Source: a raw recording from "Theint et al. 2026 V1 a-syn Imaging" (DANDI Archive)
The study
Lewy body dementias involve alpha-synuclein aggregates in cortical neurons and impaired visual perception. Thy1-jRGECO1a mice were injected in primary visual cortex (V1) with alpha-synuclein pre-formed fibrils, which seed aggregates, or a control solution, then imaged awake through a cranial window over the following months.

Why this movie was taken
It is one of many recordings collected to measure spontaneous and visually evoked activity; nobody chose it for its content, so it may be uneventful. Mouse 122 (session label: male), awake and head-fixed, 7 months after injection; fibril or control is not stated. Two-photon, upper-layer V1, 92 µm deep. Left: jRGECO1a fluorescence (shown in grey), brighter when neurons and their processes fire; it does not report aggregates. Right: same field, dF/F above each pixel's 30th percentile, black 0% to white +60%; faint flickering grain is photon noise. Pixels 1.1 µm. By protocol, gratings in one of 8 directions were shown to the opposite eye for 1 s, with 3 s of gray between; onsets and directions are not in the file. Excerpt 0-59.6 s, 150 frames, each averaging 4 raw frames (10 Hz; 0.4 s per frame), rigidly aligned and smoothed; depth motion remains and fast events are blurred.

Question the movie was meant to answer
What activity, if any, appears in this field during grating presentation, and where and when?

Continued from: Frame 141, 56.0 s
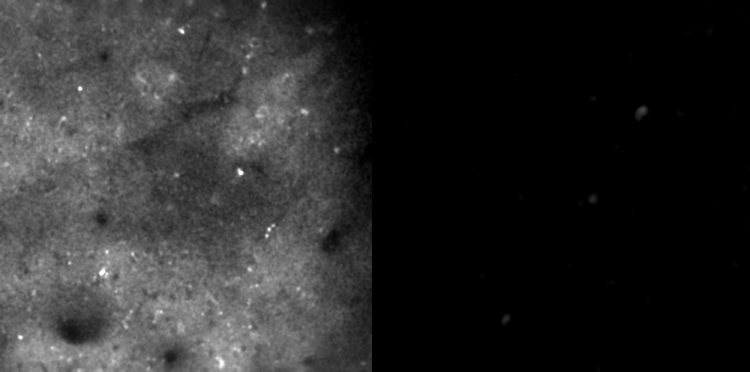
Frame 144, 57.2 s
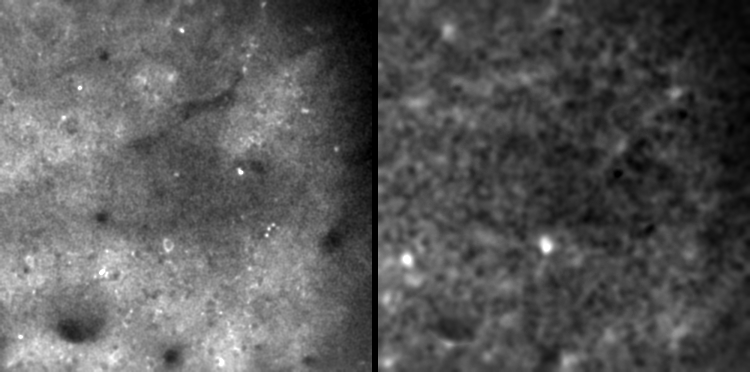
The rhythmic small soma below the central dim region fires again on schedule. It is at baseline at 56.4 s, weak at 56.8 s and among the brightest profiles by 57.2 s, 4 s after its last episode, now a clear ring of calcium-bound jRGECO1a around a dim nucleus. Its steep rise above the surrounding neuropil favours a burst of spikes. A bright soma joins on the left at 57.2 s. It is not the left-edge soma of earlier episodes, which lies about 45 µm away near the large vessel and is only weakly raised now, so a different partner shares this trial, as direction tuning could explain.

Neuropil recovers over three frames and overshoots to about 15% above its usual level, the largest shared rise of the recording so far. Synaptic and axonal input is probably strong on this trial.

The soma beyond the branching vessel fades by 57.2 s, consistent with calcium clearance. The soma between the lower vessels is strong again at 56.8 s, then vanishes within 0.4 s. That speed is possible for jRGECO1a in Thy1 mice, but the tissue's fine texture changes slightly in the same step, so a small plane shift may contribute.

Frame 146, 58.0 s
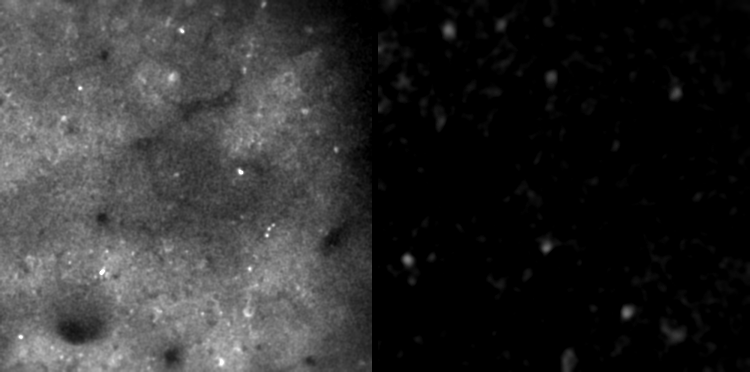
The two partner neurons separate in time, so they are probably not driven identically even when they share a trial. The rhythmic small soma falls sharply by 57.6 s while the surrounding neuropil stays raised, which fits a short burst followed by calcium clearance. The soma on the left that joined it at 57.2 s is at the top of the scale at 57.6 s, probably because it spiked longer or later. A compact soma well beyond the branching vessel brightens in that frame; it is a different cell from the one active at 56.0 s, and its position matches the cell that lit up at 49.2 s.

By 58.0 s neuropil dF/F collapses within 0.4 s, about 1 s after the small soma's onset, as it did after several earlier episodes. The vessels keep their form relative to the tissue, so suppressed or withdrawn input is likelier than lost light or a new plane. Both partner somata remain above baseline, so they probably still hold raised calcium. The ring-shaped soma in the lower field, active several times before, lights up despite the fall, so it is probably firing against the trend of the network.

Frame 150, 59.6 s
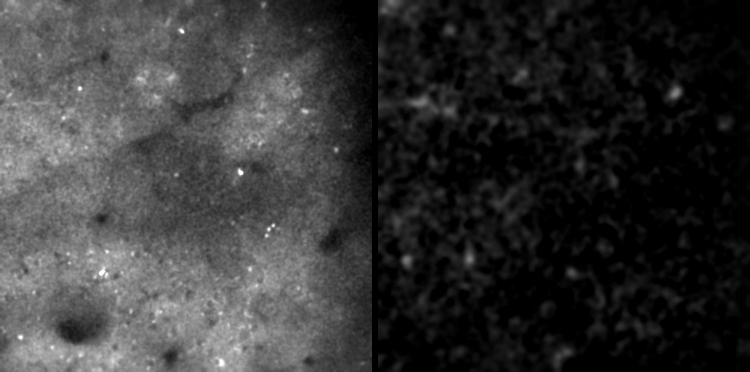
The lower-field ring-shaped soma fires one of its strongest bursts while the network around it is at a low. It is brightest at 58.4 s, when dF/F is near zero almost everywhere else and the tissue is 14% below its usual brightness, then fades at 59.2 s and is gone by 59.6 s. It was also active at 8.4 and 18.8 s, so it recurs, but mostly outside the 4 s response. The soma well beyond the branching vessel also survives the fall and stays strong to 59.2 s, so it probably keeps firing.

Shared signal returns between 58.8 and 59.2 s, with a thin process crossing the upper-left neuropil. Its length suggests a dendrite or axon; only short segments remain at 59.6 s, as calcium clearance would produce. The soma on the left active at 57.6 s reappears with a neighbour, while the rhythmic soma is not evident between its expected episodes.

Over the minute, somatic activity is sparse and cell-specific, on top of a shared neuropil signal that also tends to rise every 4 s and often falls afterwards. The small soma, with an onset in all 15 cycles, is the best candidate for grating-locked firing. Without onset times its tuning cannot be established, nor any effect of fibrils.

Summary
In this upper-layer field, spikes and strong input let calcium into neurons and jRGECO1a brightens. A small soma just below the central dim region responded in all 15 cycles from 1.2 to 57.2 s, with onsets exactly 4 s apart. It usually rose 40-60% above its surroundings but only about 17-20% at 33.2 and 49.2 s, and at times showed a process that is probably its dendrite. Other cells joined selectively: an upper-left soma in about 11 cycles, one frame later (37.6 s), and a left-edge soma in about half (25.2 s). Others fired off this rhythm, such as a left soma at 28.4 s, a group at 38.4 s, and a lower-field soma at 8.4, 18.8 and 58.4 s.

Neuropil shared the rhythm. On average it rose about 6% with the small soma and about 1 s later fell below its starting level, though with other rises mixed in (7.6, 15.2 s). Deep falls, as at 10.8, 30.4, 42.4 and 58.4 s, dimmed the tissue by 12-17% while fixed bright spots did not dim, so a shared fall in calcium fits better than light loss or absorption by blood. No plane shift large enough to explain these swings was evident. They are not too fast for jRGECO1a, which halves in 0.11-0.18 s in anaesthetized Thy1 lines (PMC6181368).

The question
The movie answers most of where and when. Activity recurs every 4 s in a few scattered somata and, more weakly, across the whole neuropil, as expected for gratings shown every 4 s. A black-screen recording from this mouse, at 4 months, has no such component, while a second grating recording from it does. In other V1 work neuropil also responds to gratings more reliably than nearby cells (PMC5519560). Gratings therefore very probably drive this activity, directly or through stimulus-locked arousal. Responses begin about 0.8-1.2 s into each 4 s cycle counted from the start of the clip, so grating onset was probably near then. Directions are unknown, so tuning cannot be shown, and no fibril effect can be inferred.

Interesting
1. The rhythmic soma responds on every cycle but weakly on two. It could be broadly tuned with one poor direction, or respond to grating onset or the luminance change. I am confident of the rhythm, much less of its cause. Align its trace to logged onsets, sort by direction, and include blank trials.

2. Partners differ between trials: the left-edge soma joins about half the cycles, and a different soma on the left, about 45 µm away, joins at 57.2 s and stays bright at 57.6 s while the small soma fades. Narrower direction tuning, or modulation by arousal, could explain this. Confidence is moderate. Compare trial-by-trial responses with direction, pupil and running; the same data would show whether the neuropil fall after a response is suppression.

3. Compact bright spots persist from 0.0 to 59.6 s with little matching dF/F. They are probably lysosomal indicator, which jRGECO1a forms in cortex (PMC4846379), or lipofuscin, and could reflect ageing or altered protein clearance. I am confident they are stable, unsure of their identity. Test emission spectra, then stain the same tissue for LAMP1 and phosphorylated alpha-synuclein, comparing fibril with control mice.

